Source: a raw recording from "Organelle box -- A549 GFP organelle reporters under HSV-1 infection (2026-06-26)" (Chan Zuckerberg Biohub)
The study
Live A549 human lung adenocarcinoma cells, each well carrying one GFP-tagged organelle marker, are left uninfected or given mCherry-tagged herpes simplex virus 1 (HSV-1) at MOI 3 and imaged on a spinning-disk confocal.

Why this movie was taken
It is one of 32 infected fields (wells B4, C4) filmed with this marker, alongside 9 uninfected fields (well A4), for an archive of organelle reporters during infection; it was not chosen for what it shows. This field is from well C4, virus added. Top left: GFP-tagged ACTB (actin cytoskeleton), the archive's maximum projection, which may not span the cells' whole depth. Top right: label-free phase reconstructed from brightfield, one plane. Bottom left: the virus's mCherry, which reports infected cells, one plane. Bottom right: Hoechst (DNA), one plane. Seven frames, at 0, 3, 6, 9, 12, 15 and 18 h after virus addition; 0.352 µm per pixel. Cells can move, divide or detach unseen between frames. Fluorescence is shown at fixed contrast with gamma 0.7, and the brightest parts can saturate; bleaching, drift and focus are uncorrected. Fields of one well may overlap and are not independent replicates.

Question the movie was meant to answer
No specific question is stated; in general, do the actin reporter, cell shape, nuclei and viral mCherry signal change over 18 h after virus addition, and if so when and in which cells?

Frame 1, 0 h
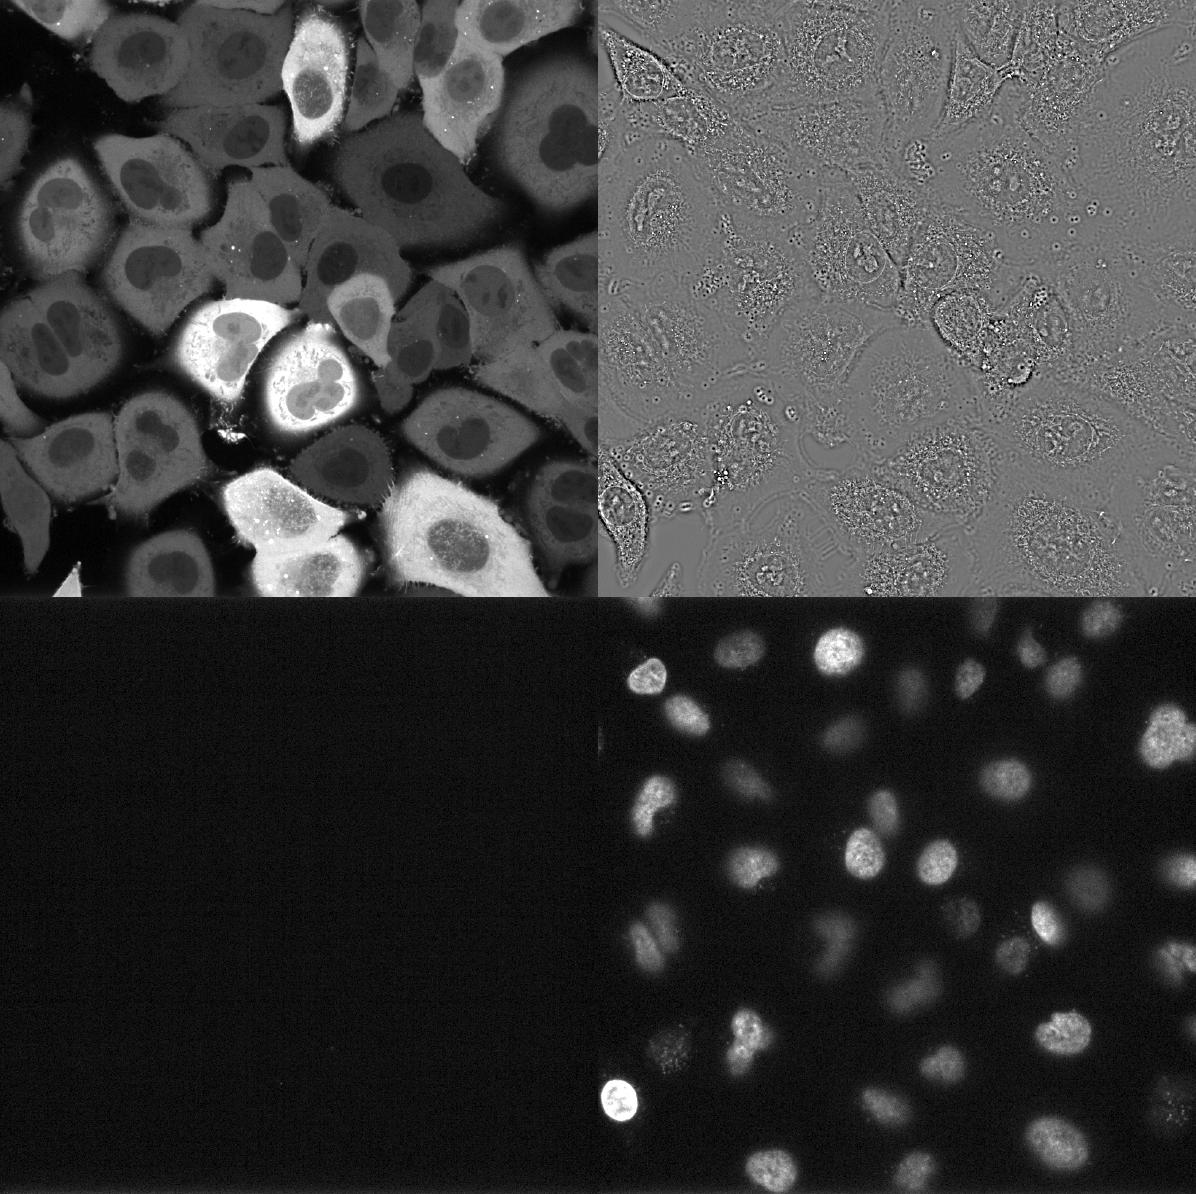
These A549 cells are lung epithelial tumour cells that spread flat and hold their shape with a cortex, protrusions and adhesions built from actin, which cycles between soluble monomers and filaments. GFP-ACTB reports both pools. HSV-1 is known to deliver its genome to the nucleus, express genes and replicate there, then remodel the nucleus and often make cells round up and lose adhesion. The experiment asks when each cell makes viral mCherry, and whether actin, shape and DNA change with it.

At 0 h the cells show no detectable mCherry, as expected before viral gene expression; this cannot tell us which cells have taken up virus. Most are well spread in a loose, gapped monolayer. GFP-ACTB fills the cytoplasm and is weaker in nuclei, with few obvious stress fibres, so much of it is probably monomer or fine meshwork. Several edges bear short actin spikes, probably filopodia or retraction fibres. Reporter level varies greatly between neighbours, more likely from expression than from differences in total actin. In the brightest cells, organelles exclude the reporter as dark spots and short rods.

Several cells already have lobed or paired nuclei, so these cannot later be credited to infection. One compact, Hoechst-bright nucleus sits in a narrow, phase-dense cell, perhaps stressed or preparing to divide.

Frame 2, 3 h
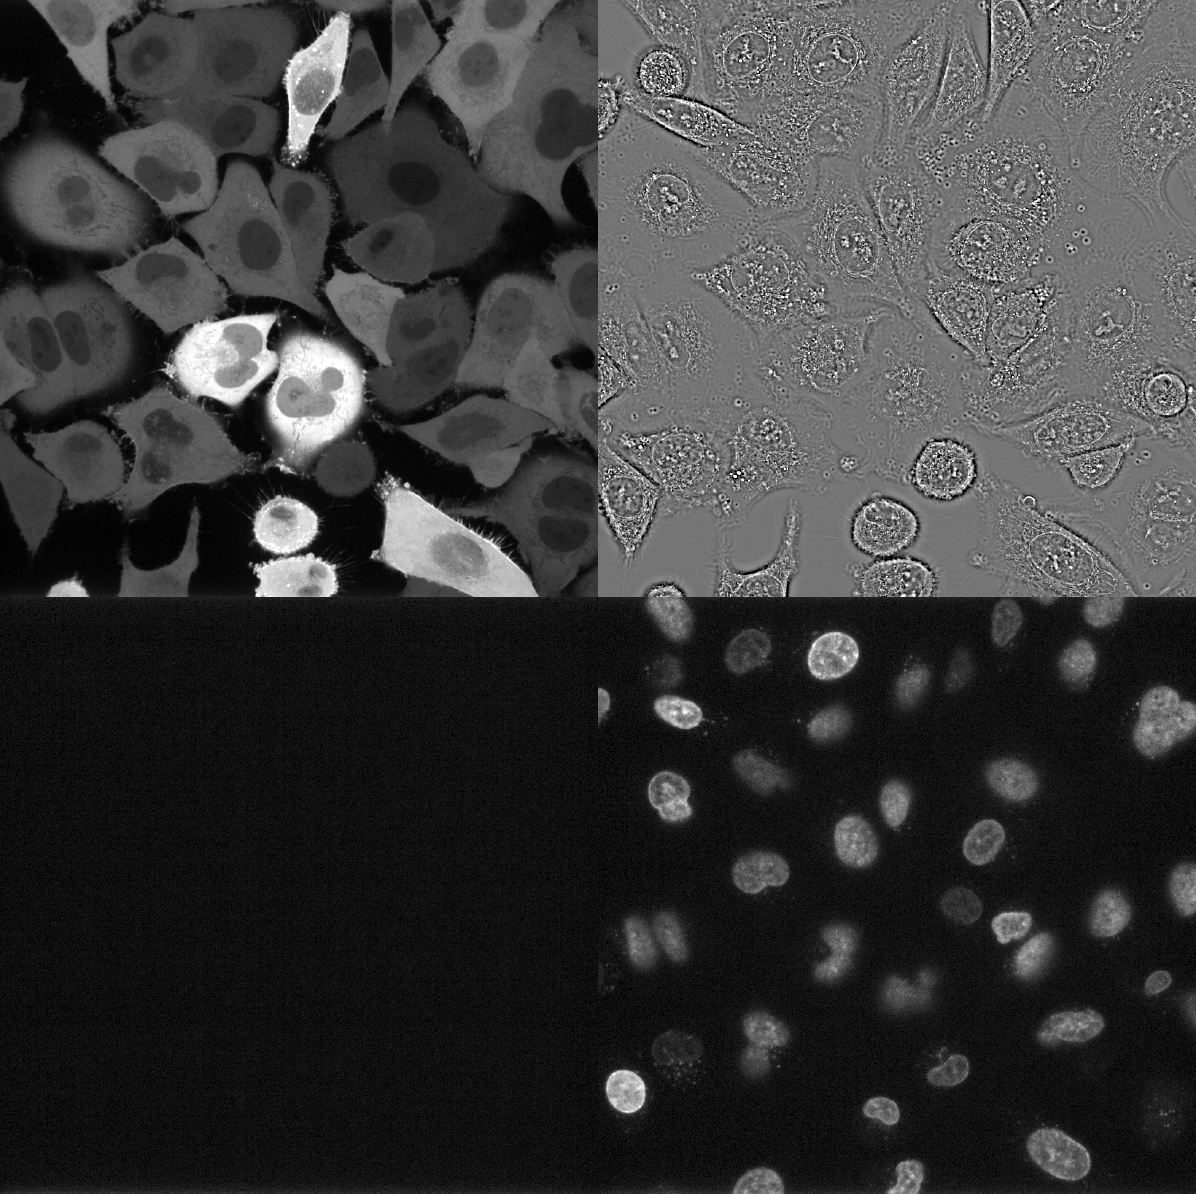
Some cells are contracting and losing their hold on the substrate before any shows detectable mCherry. Two strongly GFP-ACTB-positive neighbours that were spread at 0 h have drawn in, one into a ball, leaving thin radial actin strands that are probably retraction fibres still anchored at old adhesions. A dim cell beside them has also rounded smoothly, and bare gaps have widened around them. The large bright cell nearby has narrowed, with a comb of fine actin strands along one side. Most others remain spread, though many edges look spikier.

This is probably not mitosis: the rounded cells keep small, indented nuclei that exclude GFP-ACTB, without condensed chromosomes. Ordinary motility and imaging stress are weak explanations, because cells in three uninfected fields spread further over the same three hours while two other infected fields also contracted. Early infection before mCherry matures, or a direct effect of the added inoculum, fits better; these frames cannot separate those two.

The compact, Hoechst-bright nucleus is still single, without condensed chromosomes, which weakens the suggestion that its cell was preparing to divide.

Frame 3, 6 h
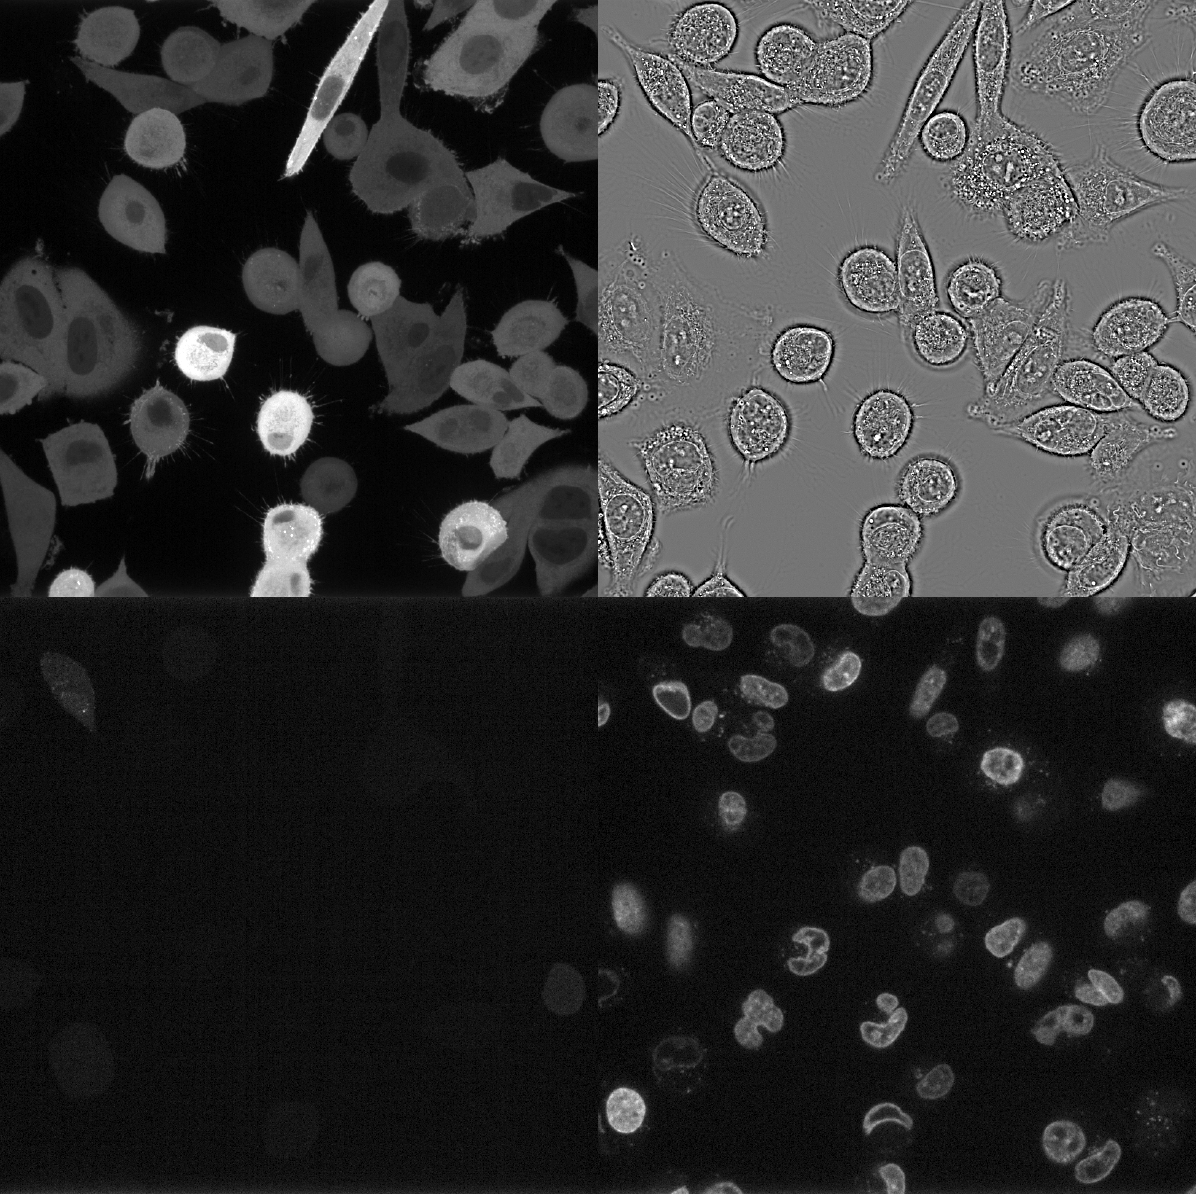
Rounding has spread from a few cells to most of the field, and the loose monolayer has broken into isolated cells and small clusters: the area covered by GFP-ACTB fell from about three-quarters to under half. Both very bright cells and the large bright cell are now compact. Radial actin spikes around many rounded cells suggest that adhesions give way while the cortex pulls inward. Uncondensed nuclei argue against mass mitosis. A few cells remain spread, including two adjoining cells at the left edge that had looked like one binucleate cell.

Viral mCherry is now detectable, clearest in a narrow cell with little GFP-ACTB. Its Hoechst signal has moved to the nuclear rim, as when HSV-1 replication compartments displace host chromatin. Several other cells are faintly positive, but many rounded cells show none, so rounding does not track the reporter cell by cell. Uninfected fields keep spreading at this age, which ties the rounding to virus addition.

One broad cell has probably fused with a neighbour: a spindle-shaped body with its own nucleus joins it through a wide neck, with no step in GFP-ACTB, although at 3 h the adjoining cell was about twice as bright. Both parts are faintly mCherry-positive.

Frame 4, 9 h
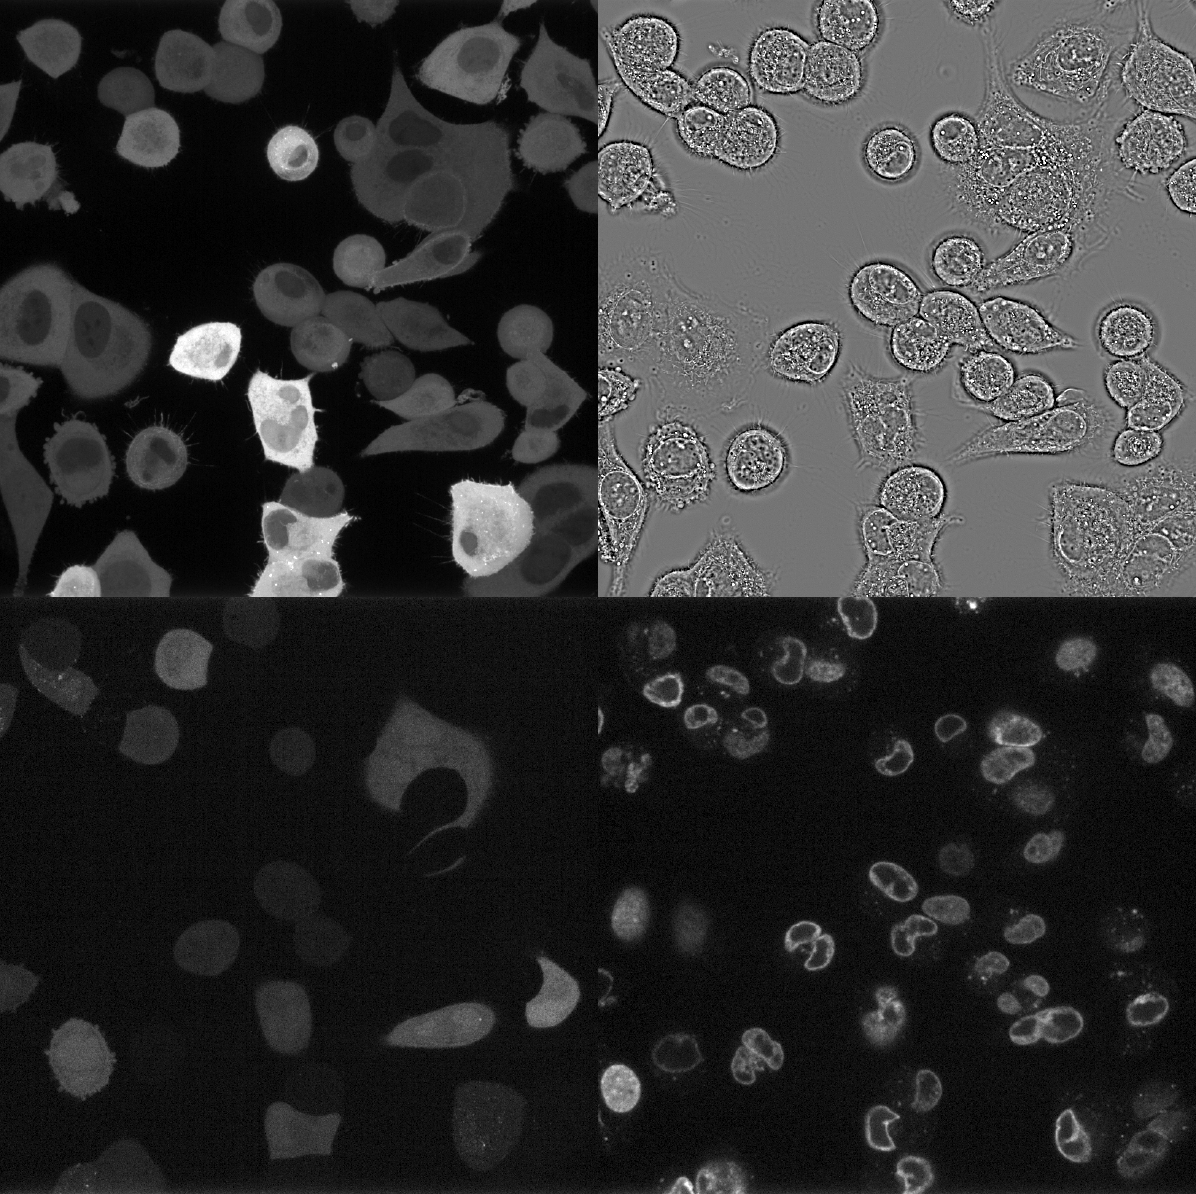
Viral gene expression has now become widespread: more than a dozen cells show mCherry, against a handful of mostly faint ones at 6 h, and levels differ severalfold, probably because genome dose and start time vary. The broad positive cell now holds two nuclei side by side in one continuous cytoplasm with uniform mCherry, as expected if it fused with the spindle-shaped neighbour. It still stops sharply at a nested negative neighbour, so those two have not fused.

Nuclei are changing too. Many more show Hoechst as a rim or crescent around a dim interior, roughly 40% against 20% at 6 h and none in two uninfected fields measured, consistent with expanding replication compartments.

Shape follows a different course. The very bright round GFP-ACTB cell, the bright pair below it and the large bright cell have all spread again into angular forms, and all but the lower of the pair are clearly mCherry-positive. Contraction was therefore reversible: actin and adhesions can still rebuild during infection. Other cells remain round, including a spiky one with almost no mCherry, and the bright spindle near the top has probably become a small positive ball.

The two left-edge cells are still spread and mCherry-negative, with evenly stained nuclei.

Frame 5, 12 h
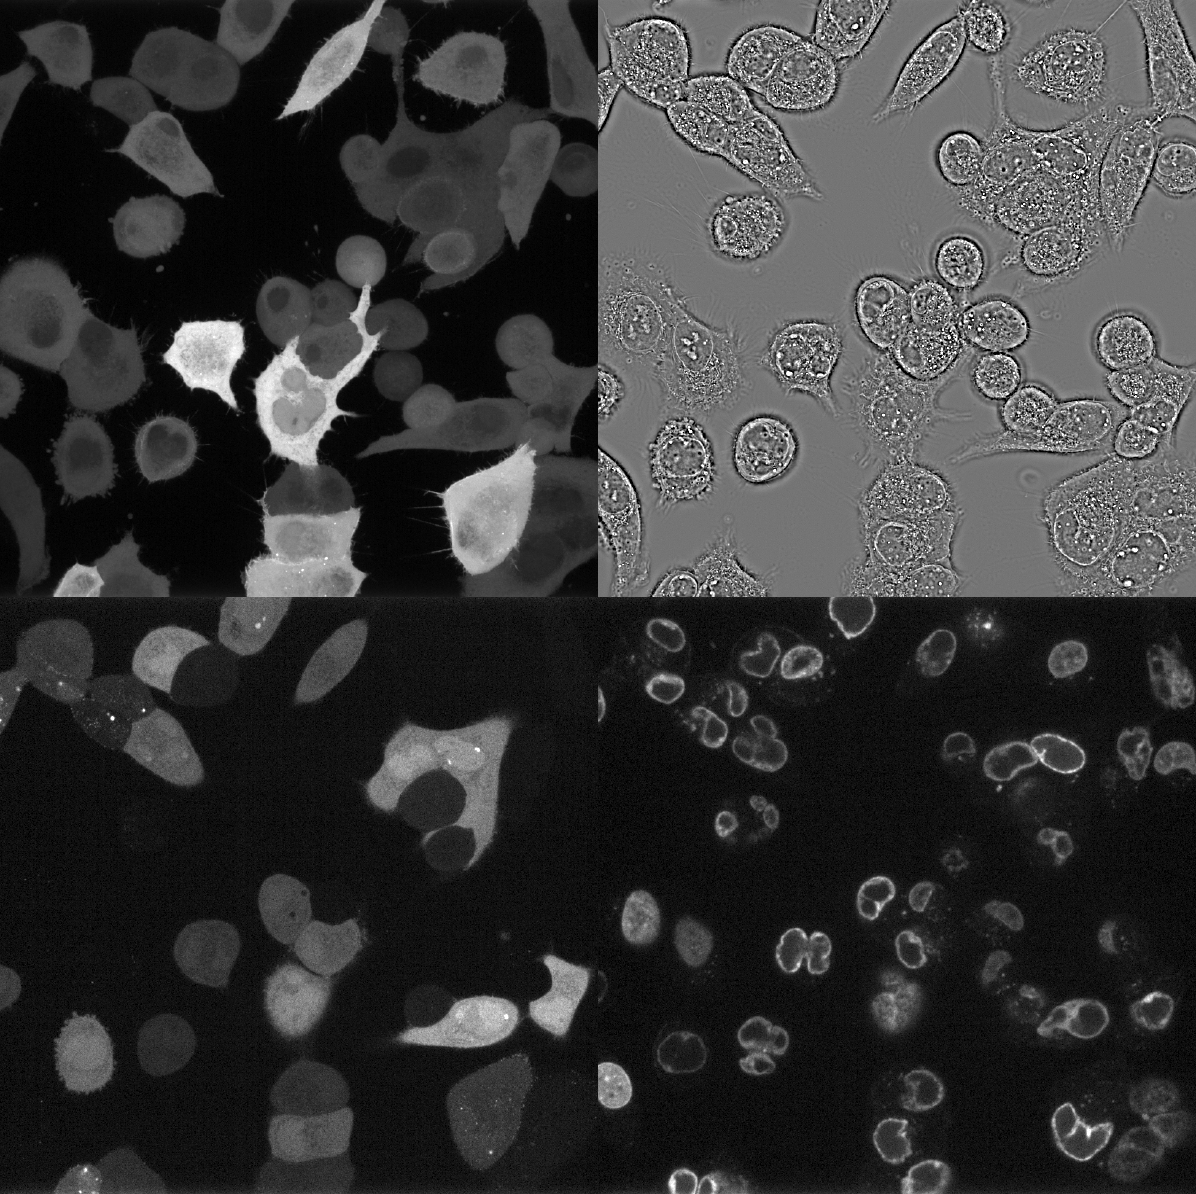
Viral gene expression is rising while many infected cells rebuild their actin. mCherry has brightened in most positive cells, including the two in the cluster above the very bright GFP-ACTB cell that already showed it at 9 h, and has appeared in others. Both neighbours nested against the broad positive cell, dark at 9 h, are now faintly positive. Their signal is too strong to be spill-over from it, and its borders remain sharp. Spreading continues: the very bright cell has wrapped a long, spiky process around a mCherry-positive neighbour, the single bright cell has grown a tail, a round positive cell near the upper left is now a spindle, and the bright cell near the top is a spindle again. Productive expression and new protrusions therefore coexist, though whether virus drives them or cells are recovering from the early contraction remains open.

In the broad cell, mCherry is now about 1.4 times stronger over both nuclei than in the cytoplasm, with bright foci, perhaps where viral protein accumulates; the tagged protein is unspecified. The elongated cell looks similar. More nuclei have a bright Hoechst rim, as expected if replication compartments keep growing.

Infection is still uneven: the left-edge pair remains spread and negative, with evenly stained nuclei, and some cells remain round.

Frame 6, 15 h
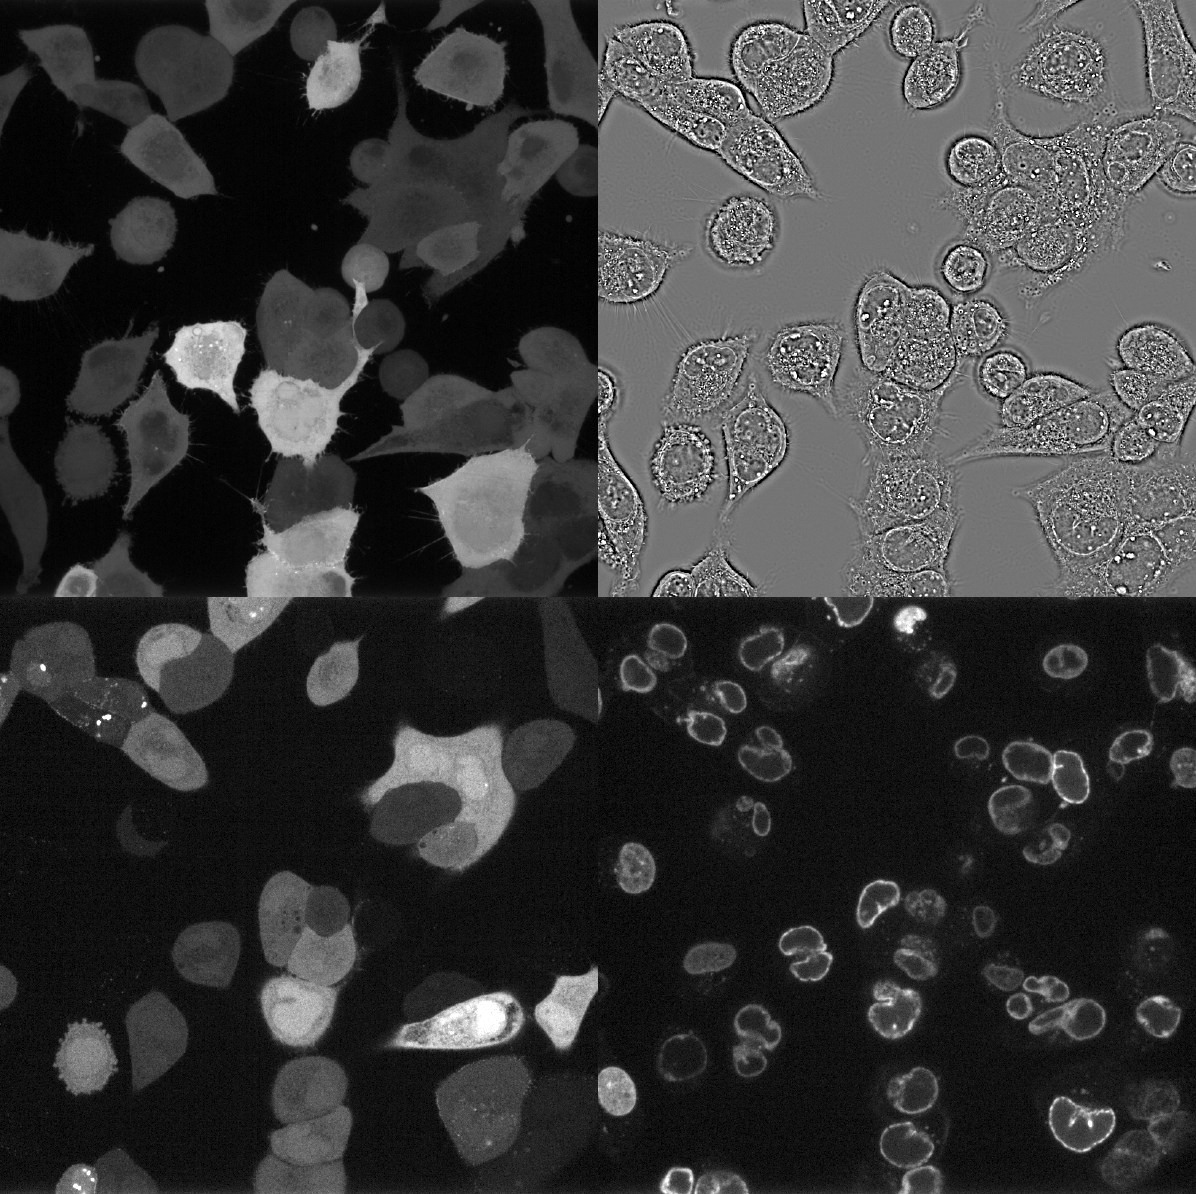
Infection is advancing in late starters while some of the earliest cells pull further ahead. Both neighbours nested against the broad positive cell, faint at 12 h, have brightened, the smaller one about fivefold. They remain below the broad cell's level with sharp borders, so each is probably expressing viral genes itself rather than sharing cytoplasm. A third cell in the cluster above the very bright GFP-ACTB cell has also switched on. Progeny virus from neighbours could explain such delays, but so could slow expression from the original inoculum. In the elongated cell, mCherry has risen sharply and nearly saturates over the nucleus, while dark, vacuole-like gaps now break up its cytoplasm, perhaps an early sign of injury.

Actin remodelling goes both ways: a round positive cell at the lower left has spread into a spindle, while the bright spindle near the top has shortened, leaving a thin tail. The left-edge cells have separated and drawn in, leaving long retraction fibres. They remain mCherry-negative with largely unmarginated DNA, so contraction again occurs without detectable viral expression.

One round, nearly mCherry-negative cell beside the shortened spindle shows a large, very bright, compact DNA mass. A smaller bright spot already lay in this cell at 12 h, so condensation probably began earlier; death is likelier than mitosis, though one plane cannot settle it.

